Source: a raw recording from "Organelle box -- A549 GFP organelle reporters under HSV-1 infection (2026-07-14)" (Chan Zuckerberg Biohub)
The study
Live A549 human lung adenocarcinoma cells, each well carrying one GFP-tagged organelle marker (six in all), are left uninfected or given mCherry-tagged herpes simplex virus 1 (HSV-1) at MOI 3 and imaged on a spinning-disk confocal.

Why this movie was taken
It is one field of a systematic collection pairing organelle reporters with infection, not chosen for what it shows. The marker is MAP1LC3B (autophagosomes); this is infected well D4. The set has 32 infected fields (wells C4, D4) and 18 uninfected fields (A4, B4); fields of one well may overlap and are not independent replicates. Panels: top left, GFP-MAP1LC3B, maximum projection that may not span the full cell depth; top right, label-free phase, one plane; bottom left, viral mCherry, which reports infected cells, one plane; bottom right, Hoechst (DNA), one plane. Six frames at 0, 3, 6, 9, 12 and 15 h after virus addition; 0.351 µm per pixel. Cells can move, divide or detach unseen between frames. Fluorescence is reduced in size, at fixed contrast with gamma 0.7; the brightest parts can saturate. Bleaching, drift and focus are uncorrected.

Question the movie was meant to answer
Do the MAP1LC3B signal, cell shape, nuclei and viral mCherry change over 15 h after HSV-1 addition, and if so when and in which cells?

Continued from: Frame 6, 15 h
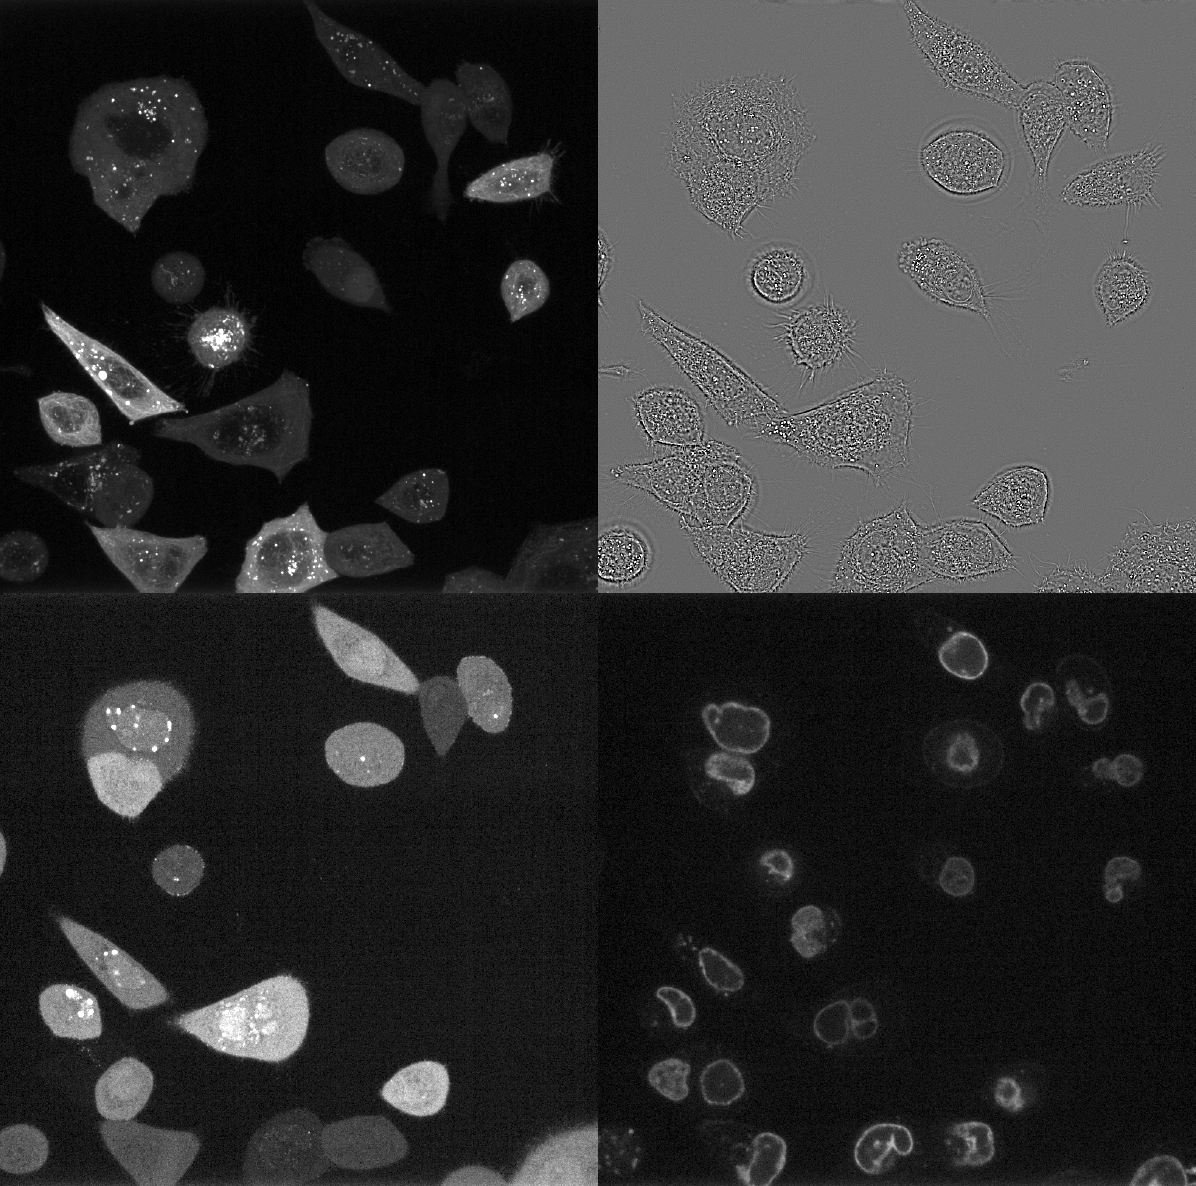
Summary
HSV-1 delivers its genome to the nucleus, expresses viral genes and turns the nucleus into a replication site; host autophagy, marked by LC3B puncta, can be stimulated by infection or restrained by viral proteins, depending on cell type [PMC9655901]. These A549 cells responded asynchronously. At 0 h they had no detectable viral mCherry, mostly filled nuclei, and LC3B puncta over a diffuse pool. At 3 h two cells, perhaps three, were barely above background, while several others had already rounded or pulled in. By 6 h expression was clear in about seven cells; late starters followed at 9, 12 and 15 h. DNA stain shifted to the rim of hollow nuclei, consistent with replication compartments displacing chromatin, and mCherry foci gathered over some nuclei from 6 h and grew afterwards. Most positives stayed attached, though the lens-shaped cell and the later-starting smooth rounded cell rounded further by 15 h. LC3B behaved differently from cell to cell. A spiky cell and the right-hand pair remained mCherry-negative, with filled nuclei, at 15 h.

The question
Largely answered for mCherry, nuclei and shape; not for LC3B. Viral mCherry is near noise at 3 h, plain at 6 h, then brighter and in more cells through 15 h. Nuclei go from mostly filled at 0 h to hollow and rim-stained, first suggested at 3 h and widespread in positive cells at 9–15 h; two uninfected fields showed almost none. Shape changes start by 3 h: cells shrink from about 48% of the field to 32%, and two other infected fields also shrink, whereas in the two uninfected fields cells spread from about 60% to 90% and some divide. Contraction therefore goes with the infected wells, but it is often reversible and also affects mCherry-negative cells, so shape does not identify which cell is infected. LC3B changes without one direction: puncta surge at mCherry onset and then fade in one bottom-edge cell, persist in others, and mass in a negative cell (9–15 h). Focus, inoculum effects and gradual dimming of diffuse GFP limit what puncta brightness can say.

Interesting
1. Contraction often precedes clear mCherry, then reverses. The top cell rounded by 3 h and the LC3B-bright spindle cell by 9 h; each re-extended as it became positive. Early viral signalling could transiently weaken adhesion. Moderate confidence in the sequence and in its link to infected wells, low in the mechanism. Test with ten-minute imaging, mock inoculum and UV-inactivated virus.

2. Nuclear hollowing can precede detectable reporter, as in the small upper-left partner at 6 h. Replication may begin before the tagged protein accumulates. Low to moderate confidence, because it rests mainly on one cell and a single plane can mimic rims. Test with z-stacks, ICP4 and ICP8 staining, and a polymerase inhibitor.

3. The spiky cell stays mCherry-negative while massing LC3B beside a filled nucleus. It could be a stressed bystander, an abortive or delayed infection, or a cell with blocked autophagic clearance. Low confidence, from one cell. Test with LC3 flux reporters that do not use mCherry, bafilomycin, viral genome FISH and interferon blockade.

